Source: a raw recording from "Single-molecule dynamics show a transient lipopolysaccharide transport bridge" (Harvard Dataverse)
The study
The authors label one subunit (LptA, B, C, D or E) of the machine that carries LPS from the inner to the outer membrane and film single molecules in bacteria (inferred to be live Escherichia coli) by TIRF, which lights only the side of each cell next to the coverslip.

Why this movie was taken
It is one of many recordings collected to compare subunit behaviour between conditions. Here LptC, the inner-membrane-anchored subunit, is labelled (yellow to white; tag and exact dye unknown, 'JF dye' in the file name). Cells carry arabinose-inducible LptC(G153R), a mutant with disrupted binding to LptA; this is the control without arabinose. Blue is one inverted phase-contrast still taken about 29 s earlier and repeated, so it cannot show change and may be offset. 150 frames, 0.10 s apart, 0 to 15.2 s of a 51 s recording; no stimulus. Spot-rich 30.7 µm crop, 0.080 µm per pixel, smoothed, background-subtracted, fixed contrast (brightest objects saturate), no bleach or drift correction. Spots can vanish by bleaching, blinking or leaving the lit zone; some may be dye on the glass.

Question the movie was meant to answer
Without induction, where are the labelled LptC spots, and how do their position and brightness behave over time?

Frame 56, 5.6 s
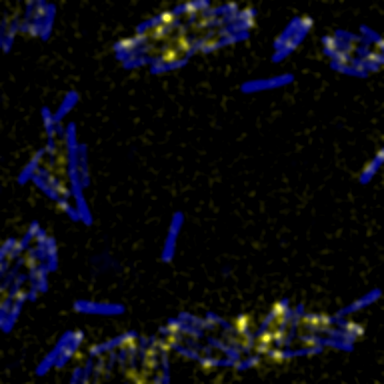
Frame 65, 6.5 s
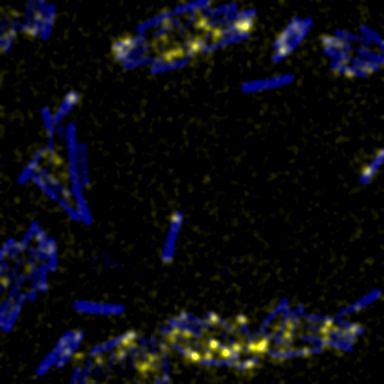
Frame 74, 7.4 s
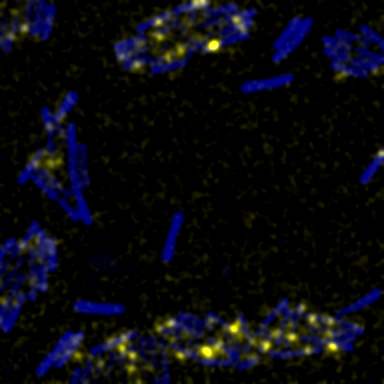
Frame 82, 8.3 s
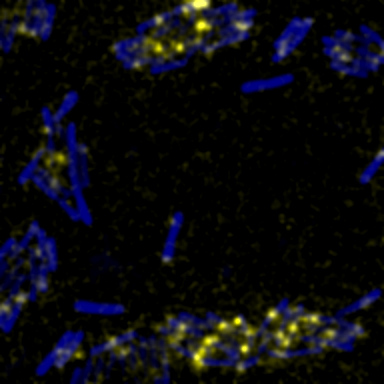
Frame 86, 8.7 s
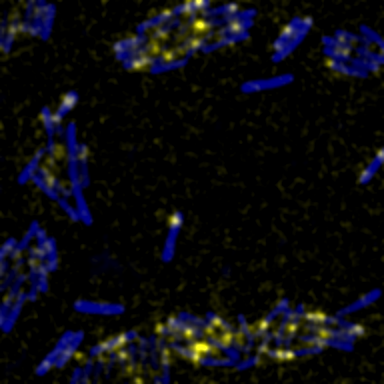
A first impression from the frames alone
One LptC spot arrives in a single step and is held for almost 10 s while other LptC turns over in the same cell. Frames: a modest spot appears in one step near 5.4 s and stays within about 0.1 µm to 15.2 s. It doubles briefly at 11.7-11.8 s and returns to its old level, while signal nearer the visible pole comes and goes. Established: inner-membrane LptC should diffuse unless it is tied through LptA to the outer membrane. Inference: this may be one docking event caught from its start and lasting seconds, which would bound bridge lifetime. A dye landing under the cell or a confined LptC could look the same, and the cell-free spot that lasted until 9.6 s shows that stuck dye can persist this long.

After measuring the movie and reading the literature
A labelled LptC spot appears and stays put
In one bacterium, a spot of a labelled lipopolysaccharide-transport protein appeared between two frames and stayed fixed for at least 9.7 seconds; it may be a protein briefly anchored in the cell envelope, but dye stuck under the cell looks the same.

LptC sits in the inner membrane and should wander unless something holds it; an Lpt bridge to the outer membrane is one such hold. The reader saw a spot in a rod at the right edge that arrives at once and stays.

What cannot be tested comes first. Cells without LptA, the remaining 36 s and the area beyond the crop are not available, so the cause of the hold stays open.

The event itself is real: one spot in one cell. At (381,153) the signal goes from 8 to 116 between frames 53 and 54 and is there in all 97 later frames, 9.7 s, ending only with the clip. The rest of the field does not jump. Position scatter is 53 x 42 nm with no growth up to 4 s, the same as the cell-free spot in this movie. Elsewhere in the visible rod no site stays lit longer than 2.1 s. The later brightening lasts about six frames, not two, and partly saturates. Smoothing and background subtraction cannot make such a step, but the crop edge could hide an approach.

The strongest rival is dye stuck under the cell, which looks identical in jitter and brightness. In five same-day movies, 3 of 3 strictly immobile arrivals were on cells, which cover a fifth of the area. The filter finds only 40% of test spots on cells against 97% on glass, so the cell count is if anything low. But the numbers are tiny and the test is post hoc. With the sixth movie, from another date, 3 of 6 arrivals were on bare glass, one lasting 6.7 s, and the enrichment is no longer significant. In the main movie nothing marks an approach, so arrival and an already held molecule lighting up cannot be told apart. Movie 004 has a close repeat, held 8.9 s, with a mobile spot seen beside the site just before; a neighbouring cell's spot confounds the measurement of that approach. The other four movies have no on-cell repeat. Induced cells show none where about 1.7 would be expected, which says little.

I put held LptC at about 55%, docking at frame 54 at about 40%, stuck dye at about 28%. One event cut off at 9.7 s gives no lifetime.

The idea is not new. The record's title is a transient transport bridge, and it lists lifetime recordings; PMC12498426 cites the study for bridge lifetime in vivo. The source text could not be opened. This is an example trace of a known behaviour, with the dye rival unresolved.

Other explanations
1. Dye landing under or on the cell, about 28%. FOR: jitter and brightness match the cell-free spot; step landings on bare glass lasting 3.1, 3.1 and 6.7 s occur in the 01032022 induced movie; pooled enrichment on cells is not significant. AGAINST: 0 strict glass arrivals in five same-day movies although 97% of test spots on glass are recovered. Dye binding specifically to cells would escape this control.

2. An already held LptC leaving a dark state, about 15% (inside the best explanation's total). FOR: no approach seen. AGAINST: no earlier light at exactly that site. It would remove the 'caught from its start' claim.

3. LptC held without a bridge (cluster, inner-membrane trap, cell contact), about 13%. FOR: the crop edge hides the neighbourhood. AGAINST: squared displacement is flat at the localisation floor, so confinement would have to be about 50 nm or less.

4. Drift, illumination change, duplicate frames or processing, under 2%. Smoothing and 2x enlargement broaden a spot but cannot make one appear and stay; a static background was subtracted, so they cannot create a step in time. The crop does hide any approach from beyond the edge, and the 150-frame excerpt cuts the dwell.

5. Chance overlap of moving molecules, under 2%: longest dwell elsewhere in the rod is 2.1 s.

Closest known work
Nearest paper opened: PMC12498426 (matching passages). It cites the source paper for in vivo findings that LPS binding stabilises the Lpt bridge and extends its lifetime. Same idea; it is itself a solid-state NMR study. What is left as new here: only one censored example trace, seen from its onset.

PMC10842706 (source paper): tried, not available. By title and record it measures the same transient bridge with these recordings.

PMC12738788: opened, matching passages have nothing on single-molecule docking.

PMC13742822: opened, no match in the short text available.

PMC8727689: title and abstract opening only; biochemical LPS-dependent Lpt complex stability.

PMC7060040: title and abstract opening only; KRas exchanging between immobile and mobile membrane states, a different system.

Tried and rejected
Loose detector: 41-113 arrivals per 1000 µm² on cells, 0-6 on glass. Rejected as evidence, since crowded moving molecules mimic stationary spots. Of its five on-cell ≥8 s candidates, only the main spot and movie 004 (200,19) survive; (69,253) jittered 75 nm, movie 005 (50,338) was saturated and wandering, (61,208) was dim.

Filter widened to 80 nm: 8 arrivals on cells (main 1, movie 004 5, movie 1830-002 2) and 4 on glass (1 movie 004, 3 in the 01032022 induced movie). More on cells, but moving molecules can pass.

Positive control: strict filter recovers 72/180 injected spots on cells and 175/180 on glass.

Jitter as a way to separate stuck dye from docked LptC failed: same values.

Approach test: negative in the main movie; in movie 004 the signal near the site just before arrival was higher than in every earlier window, but a spot in a neighbouring cell falls in the measuring ring, so it does not count as proof.

Induced against uninduced is underpowered and mixes dates.

